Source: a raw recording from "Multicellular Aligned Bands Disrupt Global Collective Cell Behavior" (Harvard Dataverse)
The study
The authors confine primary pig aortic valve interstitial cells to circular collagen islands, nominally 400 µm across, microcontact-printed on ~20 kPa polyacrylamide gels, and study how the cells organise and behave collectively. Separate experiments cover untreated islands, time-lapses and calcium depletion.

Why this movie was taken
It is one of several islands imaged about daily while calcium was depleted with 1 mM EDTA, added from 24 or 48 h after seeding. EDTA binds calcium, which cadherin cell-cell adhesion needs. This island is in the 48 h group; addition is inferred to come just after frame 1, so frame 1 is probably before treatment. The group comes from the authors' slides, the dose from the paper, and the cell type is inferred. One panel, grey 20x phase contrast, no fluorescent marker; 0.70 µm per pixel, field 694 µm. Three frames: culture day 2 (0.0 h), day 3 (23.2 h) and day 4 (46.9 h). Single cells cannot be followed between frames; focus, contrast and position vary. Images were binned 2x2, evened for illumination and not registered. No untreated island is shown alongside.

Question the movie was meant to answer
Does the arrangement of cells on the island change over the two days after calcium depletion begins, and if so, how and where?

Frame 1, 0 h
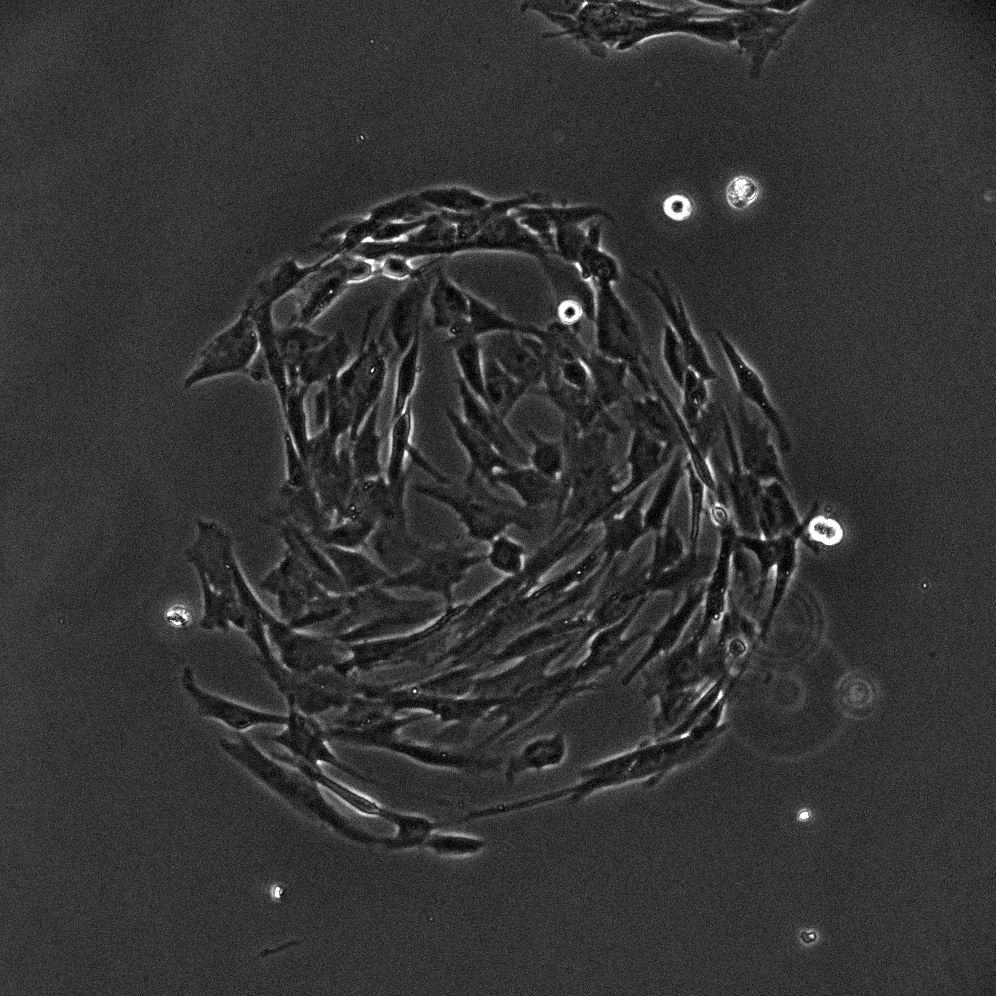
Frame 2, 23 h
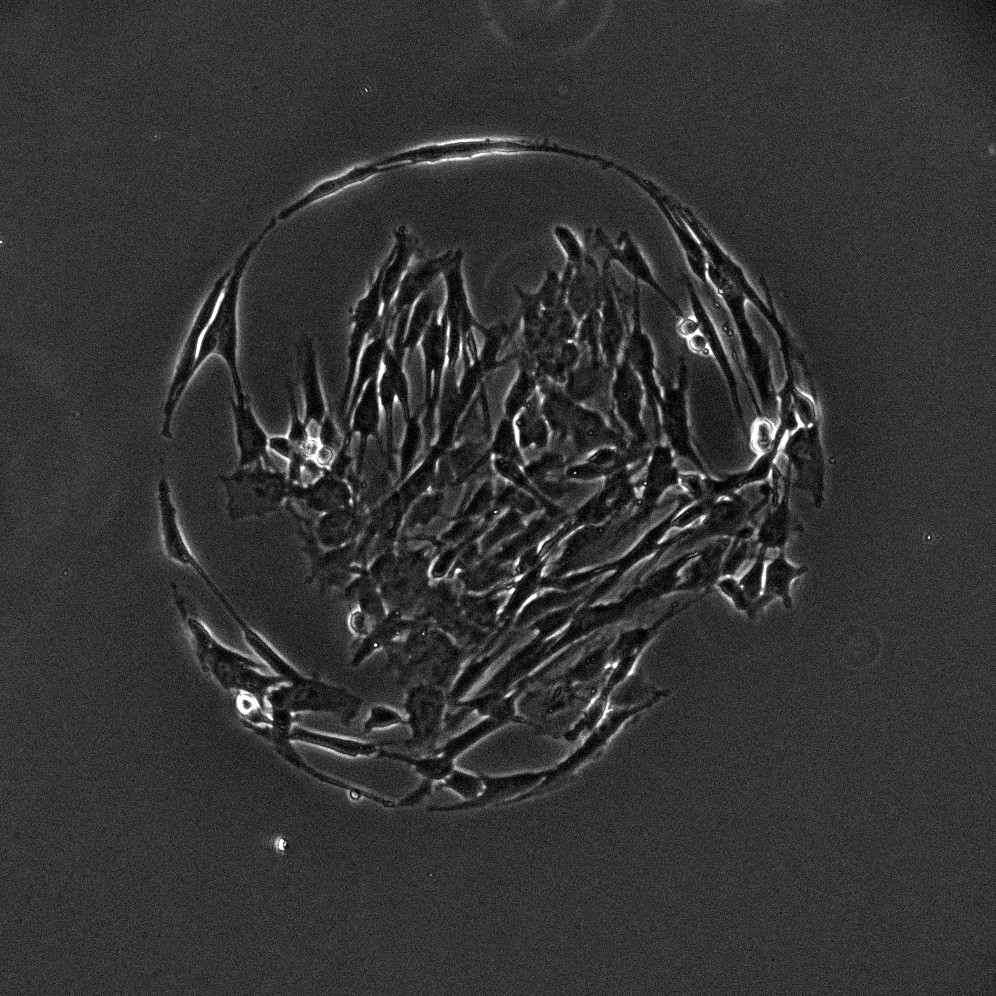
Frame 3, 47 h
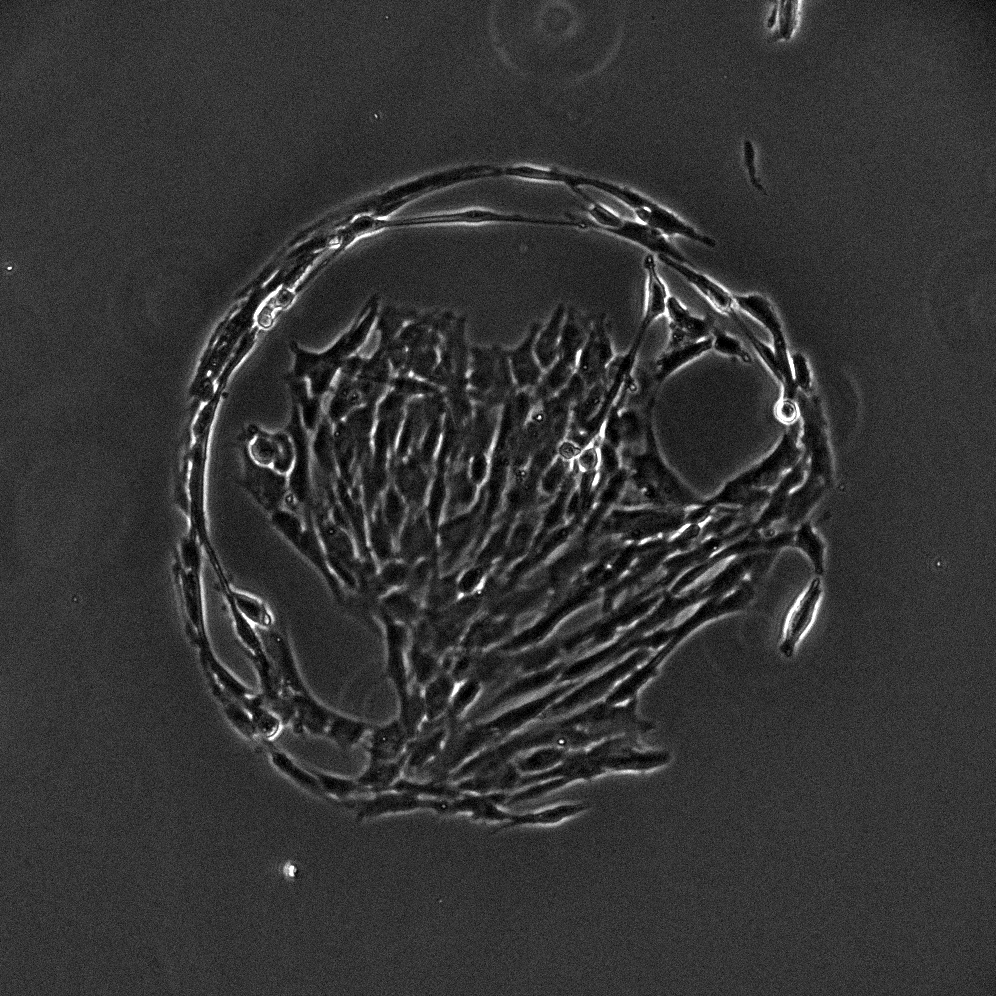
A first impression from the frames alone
The rim and interior part as two cohesive populations, and the gap stays open although cells flank both sides. Seen: a rim several cells deep at 0 h becomes about one cell wide along one arc at 23 h, while inner cells stay clustered. By 47 h the gap runs along roughly half the circumference even though part of the rim has thickened again. Established: cadherins need calcium, but collective retraction also needs contractility and cohesion. Inference: the tissue may fail where circumferential and radial cells meet, because these have little side-to-side contact there. Persistent bareness suggests either tension holding the inner edge back or collagen altered or removed from the gap. Sparse cover on day 2 and EDTA effects on integrins are alternatives.

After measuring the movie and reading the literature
Edge ring and inner cells part, unevenly
On one of four islands of heart-valve cells given a calcium-removing agent at 48 h, a bare crescent separated the ring of cells at the edge from the mass inside by the next day, but the crescent then shifted and partly refilled, and without an untreated island its cause is unknown.

No untreated island, hourly record or force measurement exists here, so what follows is a description of one island, with its cause untested.

At 0 h the island is a patchily filled disc with a curved edge band and an open bare bay on the left. A day later a bare crescent lies between a thin edge ring and a cohesive inner mass. After alignment on three debris specks, the change is real: a ring with a bare gap behind it occupies 54, 151 and 101 degrees at 0, 23 and 47 h, and the largest enclosed void goes from about 2,000 to 17,000 to 11,000 um2. The upper ring keeps its radius while its depth falls to about 20-30 um, then recovers to 46-48 um. Binning and background correction could not create this.

The reader's account needs correcting. The gap peaks at 23 h and covers 28%, not half, of the circumference at 47 h. It moves: 31-44% of the ground bare at 23 h remains bare at 47 h. The ring spreads inward at the top while the inner edge withdraws there but advances further left. Reoccupied ground is still adhesive, arguing against wholesale collagen loss. Total bare area at 47 h is only 4-19% above 0 h, so existing bareness was largely redistributed. The left bay predates EDTA and the ring was laid across it; the upper, right and lower-left voids opened in ground not bare before. A seam between circumferential and radial cells did not predict the gap: median correlations were near zero, although one or more of 36 settings reached a nominal, uncorrected extreme.

Of four 48 h islands, one parted; the other three scored 0-14 degrees in every frame. Two 24 h islands scattered by day 4, one scoring 155 degrees but in short broken runs. ROI5 was also more bare than ROI14 and B1_ROI9 at day 2, confounding EDTA with cover.

Local withdrawal of a cohesive sheet from a margin-held ring is slightly favoured by smooth concave edges, a round second void and a chord-like strand; rearrangement of patchy cover is almost as likely.

Contractile sheets that open holes are known (PMC10008632). Fibroblast islands that condense, with alignment altered by EGTA, are known too (PMC8478414). Only the ring-core location is left, and the source paper could not be read. This is an ordinary-looking single case; density-matched untreated islands imaged hourly would settle it.

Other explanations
1. Patchy day-2 cover rearranged by migration, division and cell loss, without sheet retraction (about 40%). For: bay present at 0 h; near-unchanged total bare area; ROI5 was more bare at day 2 (12.5-14.3% of hull) than ROI14 (2.8-2.9%) or B1_ROI9 (2.9-3.9%), though ROI5's figure includes the bay and lower-right notch. Against: the upper and right voids opened in covered ground with smooth fronts.

2. EDTA weakening cadherin or integrin contacts as the trigger (about 10%). For: inferred timing only. Against: 0 of 3 sister islands; interior became more radial at 30-90 deg, whereas EGTA removed radial boundary alignment in PMC8478414.

3. Collagen lost or altered in the gap (about 4%). Against: 56-69% of the 23 h bare area was no longer bare at 47 h. Ground bare in both frames is untested.

4. Circumferential-radial seam as the site of failure: tested, not supported. Over 36 comparisons (bins, offsets, bands, two frames), the correlation of 0 h mismatch with later bareness ranged -0.35 to 0.22 (23 h) and -0.06 to 0.37 (47 h), medians -0.10 and 0.08. The smallest circular-shift p was 0.09 at 23 h but 0.0 in at least one 47 h setting, uncorrected, so a weak effect is not excluded. ROI14 has mismatch in 4-5 of 12 sectors without a crescent.

5. Processing artefact (<1%). Single unaveraged images; 2x2 binning and background division cannot make a 100 um wide void with sharp cell borders. Excerpting to one frame a day does hide when and how it opened.

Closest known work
PMC10008632 (opened, passages), nearest: contractile smooth muscle sheets spontaneously open a hole, retract, and leave strained cells across it; modelled as brittle fracture then active dewetting. Same: contractile mesenchymal sheet, hole, bridging cells. Differs: unconfined, no chelator, 3D clusters follow, no margin-held rim.

PMC8478414 (opened, passages): rat embryonic fibroblasts on circular patterns condense and retract on soft substrates; radial boundary alignment needs contractility and cell-cell adhesion; EGTA at 24 h gave circumferential boundary cells at 48 h with traction unchanged. Same: circular island, chelator, circumferential edge. Differs: cell line and chelator; no rim-interior crescent in the passages read; EGTA result points away from adhesion loss causing retraction.

PMC4309897 (abstract only): epithelial closure over non-adherent gaps, a contrast case.

PMC10334361 (source): could not be opened.

Left as new: only the location, a crescent between a margin-held rim and a cohesive core, on one island.

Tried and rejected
Two early segmentations let phase halos absorb the crescent into cells; their cover figures are not used. Circle fits were poor because the island is not round, so a convex hull and one registered centre were used. Direct correlation of frames 1 and 3 gave an edge artefact (78,0); the fiducial shift (14,-22) was only its third peak and was used because three specks agree. ROI18 frame 2-3 bare fractions are discarded (hull merged with a neighbour). My first draft said only the upper arc and right hole opened in covered ground; a check shows the lower-left void did too (5% bare at 0 h), and this is corrected. The lower-right notch was not counted as rim parting. ROI14's truncated outline is present from day 1, suggesting an incomplete print there.

